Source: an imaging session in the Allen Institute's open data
# Somatostatin cells take turns: during the picture, at its end, and in the gap

Somatostatin (Sst) interneurons of visual cortex are usually described as a chorus. They sum the activity of nearby pyramidal cells and return inhibition whenever there is something large to see. In this mouse, which was watching eight pictures it had seen in 40 earlier sessions, 16 of 26 Sst cells roughly fitted that description. The other ten were most active when the picture was gone. Five responded just after a picture vanished, four of them almost solely to one of the eight. Five more dipped with a picture and climbed through the blank that followed.

The majority held a surprise too. Their response to a given picture depended about as much on where the eye was pointing as on running and arousal, their best-known influences, and more so while the mouse kept running.

## The circuit and the experiment

Other work has established that most upper-layer Sst cells inhibit the dendrites of pyramidal cells. They respond well to large, high-contrast stimuli, and they trade inhibition with a second class of interneuron, the VIP cells, which prefer weak stimuli (Dipoppa et al., 2018, Neuron; Millman et al., 2020, eLife). The timing of Sst activity therefore helps to set when a pyramidal cell can listen to its dendritic inputs.

The mouse was a seven-month-old male, head-fixed on a running disc, whose Sst cells made the calcium indicator GCaMP6f. Four visual areas were imaged together, about 11 times a second. Twelve cells lay in primary visual cortex (V1), at depths of 155 and 265 µm. Six lay in the lateral area (LM, 240 µm), five in the anterolateral area (AL, 265 µm) and three in the anteromedial area (AM, 210 µm). Calcium signals are given as percentages of resting fluorescence.

For an hour, a natural picture flashed for 250 ms, followed by 500 ms of grey. It repeated until it changed to another, and a prompt lick after a change earned water. There were 283 changes, five of them with free water, and 191 flashes were omitted without warning. Five minutes of grey came before and after the task, and ten showings of a 30-second film ended the session.

The mouse ran for 79% of the task and performed modestly, often licking too early. In the first 43 minutes it caught 74 of 185 changes (40%) and licked at 5 of 26 sham changes (19%). It then caught none of the remaining 93, which gives a view of the same cells without reward.

## Three groups divide the flash cycle

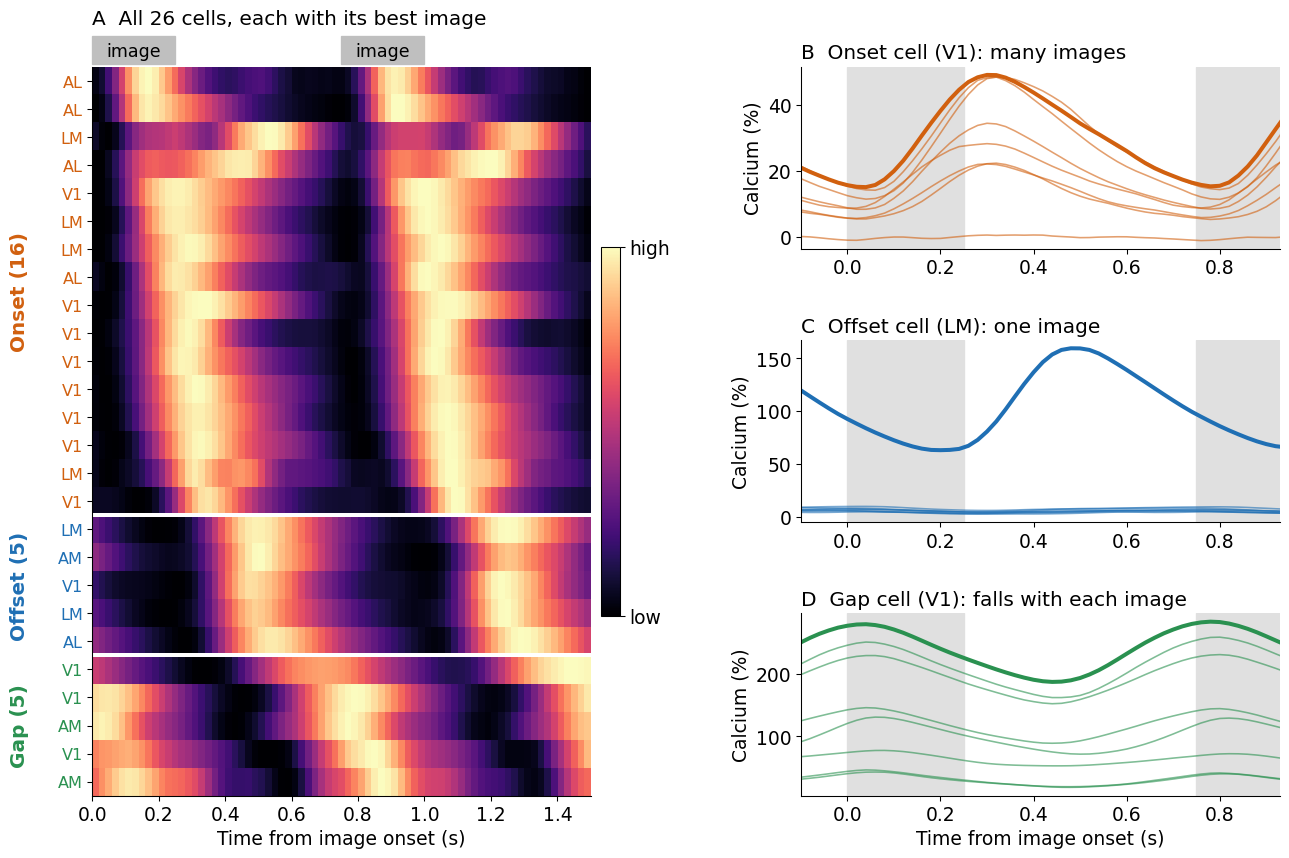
Every cell followed the rhythm of the flashes, but at different phases. Sixteen **onset cells** rose during their best picture, reaching half their rise after a median of 145 ms (range 80–255 ms). Five **offset cells** reached that point at 360–385 ms, after the picture had gone. Five **gap cells** reached it at 475–670 ms and were highest around the arrival of the next picture. Panels B to D show one cell of each kind, with one line per picture.

At least 24 of the 26 cells kept their group in either half of the trials. The borders are not perfect. Two onset cells added a second rise after the picture, and timing could depend on the picture. Only three gap cells dipped with all eight. The other two, both in V1, dipped with two or three pictures and rose weakly with others, as onset cells do. One of them also lay close to the offset group.

The groups were intermingled. V1 held all three, offset cells occurred in all four areas, and gap cells occurred in V1 and AM. Because neighbours peaked at opposite phases, timing probably reflects which inputs each cell selects from its surroundings.

## Offset cells report the end of one particular picture

Most onset cells responded to several pictures. In the median onset cell, the other seven pictures evoked on average a third of the response to the best one, on held-out trials. In four of the five offset cells that figure was a tenth or less. The fifth, in AL, favoured two pictures. Two onset cells also responded to a single picture.

The clearest offset cell, in LM, rose by about 100% after its picture and hardly at all after the others. On 99% of that picture's repeats it exceeded the level that other pictures reached only one time in twenty. The response needed a real picture. When the preferred one was omitted from its sequence, the response dropped from 92% to 7% in this cell and from 48% to 2% in the V1 offset cell.

Across four areas, the five cells reached half their rise 110–135 ms after the picture disappeared. That resembles the delay of onset cells after a picture appears. They are therefore probably giving an ordinary visual response to the return of grey, although with only one flash duration a long fixed delay cannot be excluded.

One clue suggests what they detect. The strongest LM offset cell and the AM offset cell preferred the same picture, and it was the one that constricted the pupil most and sent the most stray light to the detector. My guess is that these two cells respond to the dimming of a large bright region. Whatever the feature, inhibition from such cells would carry the identity of a picture into the blank after it.

## Gap cells climb when a picture fails to arrive

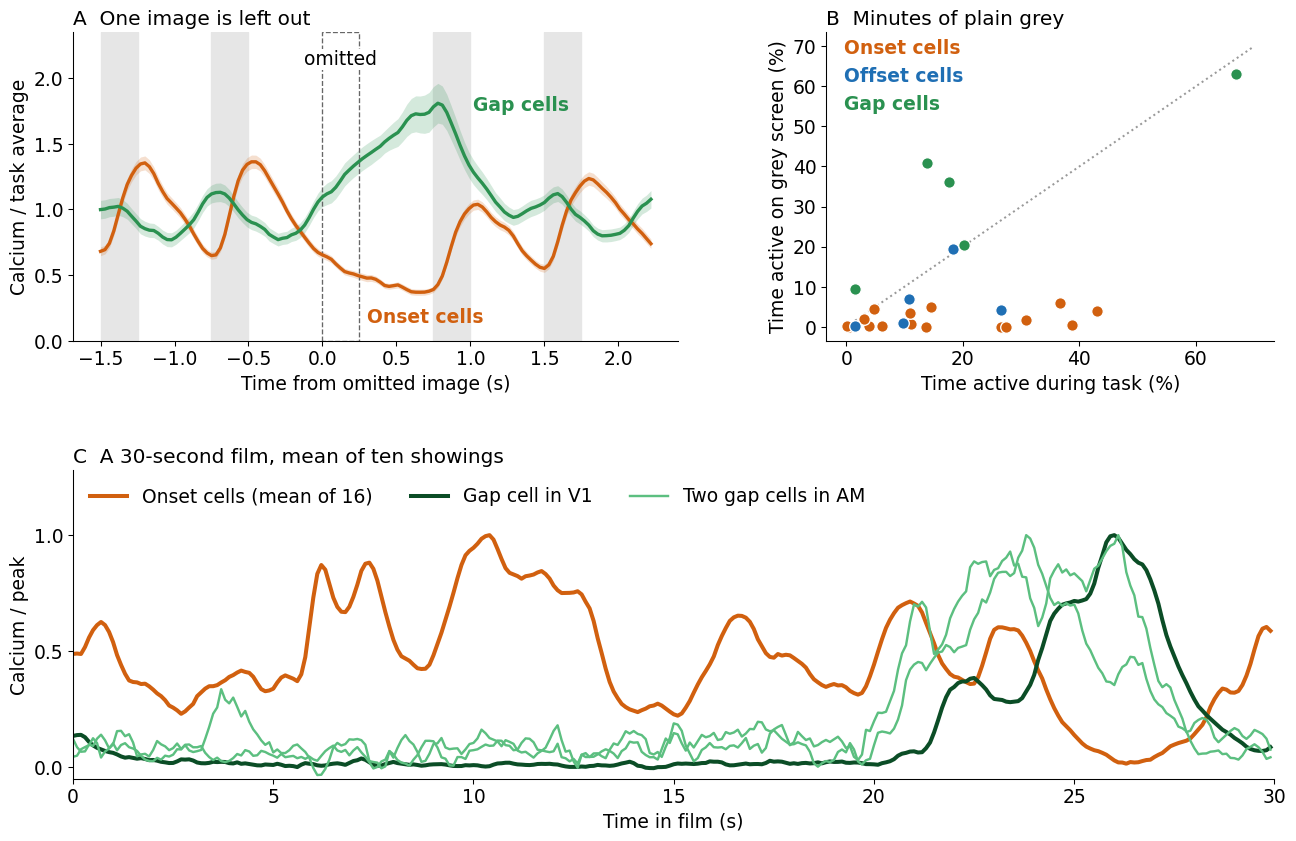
An omission pulled the groups apart (panel A). Onset cells decayed to a median of 30% of their usual level for that moment. Four of the five gap cells instead reached 1.8 to 2.7 times their usual level (each p < 0.001), and fell when the next picture came. The fifth showed no reliable effect. In three of the four, the effect was undiminished after the mouse stopped working, and all four showed it when running speed was steady.

This looks like a signal of surprise, but two observations argue for something simpler. The climb began before the missing picture was due and continued smoothly through that moment. Gap cells were also active during minutes of plain grey, when no picture was imminent (panel B). There they spent a median of 36% of the time clearly above their noise level (range 9–63%), against 0.5% for onset cells (0–6%). This leaves out the first 90 seconds of imaging, when one onset cell was very active.

The likeliest account is that pictures interrupt an ongoing activity, and an omission gives it longer to recover. Recovery is not the whole story, however. The strongest V1 gap cell averaged anywhere from 34% to 267% between flashes, depending on the picture, compared with about 60% and 130% in the two grey periods. Some pictures thus left it more active than no picture at all, which suggests a rebound or a delayed excitation. Activity on grey was also not fixed. Another V1 gap cell was active for 81% of the first grey period and only 13% of the second.

In other work, suppression by familiar pictures and ramping during omissions are the signature of VIP cells (Garrett et al., 2020, eLife). A study of passively viewing mice found such ramps even in naive animals and attributed them to recovery from the stimulus. It classed only 2–7% of Sst cells in visual cortex as stimulus-inhibited (Huang et al., 2026, Science Advances). Five of 26 is a larger share, but the sample is small and the criteria differ.

## A film silences three gap cells and wakes other cells

Three gap cells, one in V1 and two in AM, were nearly silent for the first 20 seconds of the film (panel C above). The V1 cell dropped from about 130% on the preceding grey screen to 4%, and the AM cells from 15% and 8% to about 2%. Light level may contribute, since stray light and a narrower pupil indicate that the film was brighter than the grey. All three then came on during the same passage, at about 22–28 seconds. The V1 cell averaged 129% there and rose on all ten showings, whether the mouse ran or stood. One of the AM cells joined mainly when the mouse ran.

That passage contained the onset cells' quietest moment. Their mean signal fell from 20% over the first two-thirds of the film to 2% at about 26 seconds, just as the V1 gap cell peaked. Onset cells, or other interneurons driven along with them, may hold gap cells down. This is a single passage, though, and a simple seesaw does not fit everything. The AM cells came on about four seconds before the onset cells went quiet. The other two gap cells ignored the passage, and one of them instead peaked above 300% about four seconds into the film. The passage, whose frames were unavailable, may simply contain features that the three cells prefer.

The film also showed how little eight pictures reveal about a cell. Thirteen of the 16 onset cells were more active during the film than late in the task, and the median ratio across all 16 was 1.6. One LM cell gave barely a 1% response to its best picture and never exceeded 41% in the whole hour. About 17 seconds into the film it exceeded 100% on every showing. Its near silence in the task was selectivity.

## Gaze can change which picture an onset cell prefers

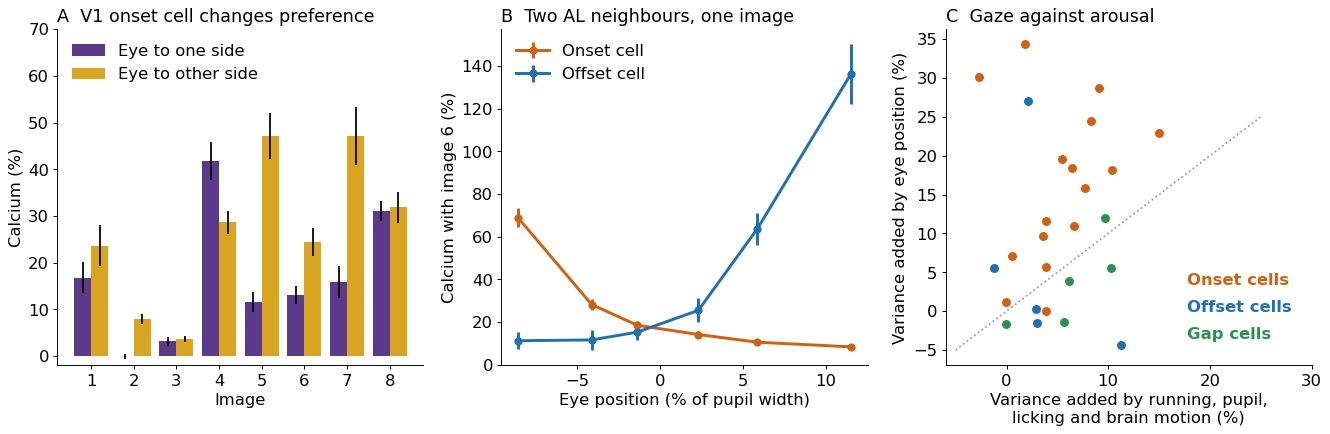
The mouse shifted its eye about once every six seconds, typically by 12% of the pupil's width, and then held the new position. One V1 onset cell preferred picture 4 with the eye to one side and pictures 5 and 7 with the eye to the other (panel A). An onset cell and an offset cell about 140 µm apart in AL both responded to picture 6, but at opposite eye positions. Across the range of gaze, one fell from 69% to 8% while the other rose from 11% to 136% (panel B).

In the median onset cell, picture identity and slow drift predicted 24% of the flash-to-flash variance on held-out trials, and adding the animal's behaviour raised this to 52%. Eye position alone supplied 17 percentage points that nothing else could. Running, pupil size, licking and brain motion together supplied 5, and gaze outweighed them in 15 of the 16 onset cells (panel C). That ranking owes much to a mouse that seldom stood still. In the last 17 minutes, when it stood for nearly 40% of the time, the two were about level, at 7–10 points each.

A cell's profile across the eight pictures correlated at 0.85 between separate trials with similar gaze, but at only 0.54 between opposite gazes. Eye position did covary with running (r = 0.41), but running does not account for its effect. Across 125 gaze shifts during which both picture and speed stayed the same, responses changed as the cell's usual dependence on gaze predicted (median r = 0.50). Movement of the brain is also an unlikely cause, since it would dim or brighten a cell for all pictures alike.

The probable mechanism is plain optics. A shift of the eye slides a different part of the picture over the cell's receptive field. These Sst cells would then pool over a region small enough, or structured enough, for that shift to matter. Three of the five offset cells showed no detectable gaze effect, as expected if they respond to something large and uniform.

Running still mattered. With picture and gaze accounted for, it multiplied onset responses by a median of 1.9, and the increase was significant in 14 of 16 cells. On a grey screen it left most of them nearly silent. This agrees with earlier findings that running boosts Sst cells during visual stimulation but little in darkness (Pakan et al., 2016, eLife). The other groups had no common rule: running multiplied the activity of one AM gap cell by six and cut that of the AM offset cell to 0.4.

## Responses to a favourite picture build over its first repeats

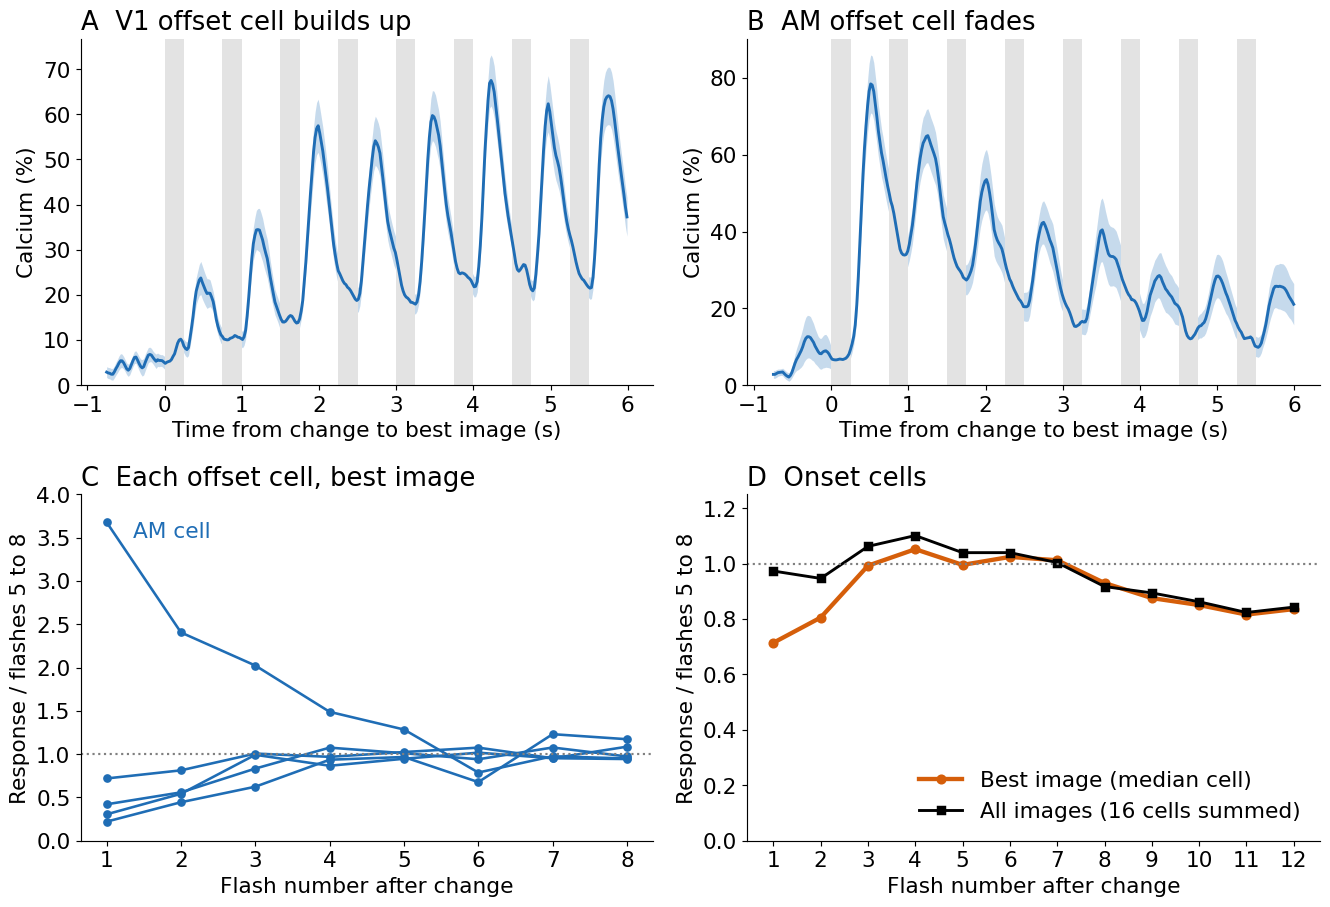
A change of picture was the rewarded event, yet most cells responded less to the first flash of their best picture than to the next several. After allowing for calcium left from earlier flashes, the first response of the median onset cell was 73% of its response to flashes five to eight. It caught up by the third flash, 1.5 seconds later, and sagged to about 85% by the tenth (panel D).

Four offset cells built up as well, starting at about 20%, 30%, 40% and 70% of their later responses (panels A and C). The AM offset cell did the reverse (panel B). Its first response was more than three times its later ones, so it mainly signalled a change to one specific picture. The LM cell that preferred the same picture built up, so the direction is not dictated by the stimulus.

Licking and reward do not explain the build-up. After the mouse had stopped working, onset cells still started at 74%, and all five offset cells kept their direction. No group clearly distinguished caught from missed changes once movement and gaze were accounted for.

Averaged over all eight pictures, the build-up was unreliable. Some onset cells responded less to a change, but four responded 25–40% more. Summed over the 16 cells, the first flash evoked 97% of the response to flashes five to eight, and no less than the flash just before the change. These cells therefore give no sign that a new picture meets less inhibition overall than a repeated one.

Synapses from pyramidal cells onto Sst cells are known to strengthen with repeated use. That could explain the build-up, although it would have to outlast half a second of grey. A nonlinear calcium indicator could also exaggerate growth in the strongest responses. Nor is growth a general law of Sst cells, since most of them weakened during sustained high-contrast stimulation in another study (Heintz et al., 2022, Nature Communications).

## A chorus is clear only among V1 onset cells

Once picture, gaze and arousal were accounted for, V1 onset cells still fluctuated together from flash to flash, with a mean correlation of 0.21. Their correlation with onset cells in LM and AL was 0.06. Within LM or AL it was only about 0.03, though several of those cells responded faintly, which lowers any correlation. Onset cells shared almost nothing with offset cells (0.02) or gap cells (−0.02).

Within V1, position made no detectable difference. Pairs at the same depth correlated at 0.19, and pairs 110 µm apart in depth at 0.22. Correlation did not fall with sideways distances of up to about 275 µm, although 28 pairs would reveal only a steep decline.

Part of this structure survived without a stimulus. Across all 325 pairs, cells that fluctuated together during the task tended to do so on the grey screen (rank correlation 0.40, p < 0.001). This held with running, pupil and gaze accounted for, and for pairs in different imaging planes. Similar picture preference was a much weaker predictor (below 0.2). The coupling itself was weak on grey, averaging 0.07 among V1 onset cells. They may draw on a common pool of pyramidal input that spans a few hundred micrometres and is mostly idle without a stimulus.

Gap cells formed no rival chorus. The two in AM had almost the same average time course in the film (r = 0.90), yet their spontaneous fluctuations on grey were slightly opposed (r = −0.14). Their likeness seems to come from what the stimulus does to each.

## What remains open

These are 26 cells from one mouse on one day, and active cells are easier to find than silent ones, so the proportions are rough. Resting brightness drifted, which blurs comparisons between early and late. The three groups describe behaviour and need not be three molecular types. In other work, visual responses differed between the major genetic classes of interneuron but not detectably between their subtypes (Bugeon et al., 2022, Nature). This mouse line also labels some fast-spiking interneurons, 6–10% of labelled cells in most of cortex and about 3% in upper V1 (Hu et al., 2013, Frontiers in Neural Circuits). Such rates could account for one or two of the unusual cells, but hardly for ten.

No pyramidal or VIP cells were recorded, so every wiring account above is an inference. Varying the length of the flash would test whether offset cells are truly tied to its end, and silencing onset cells would test whether they hold gap cells down.

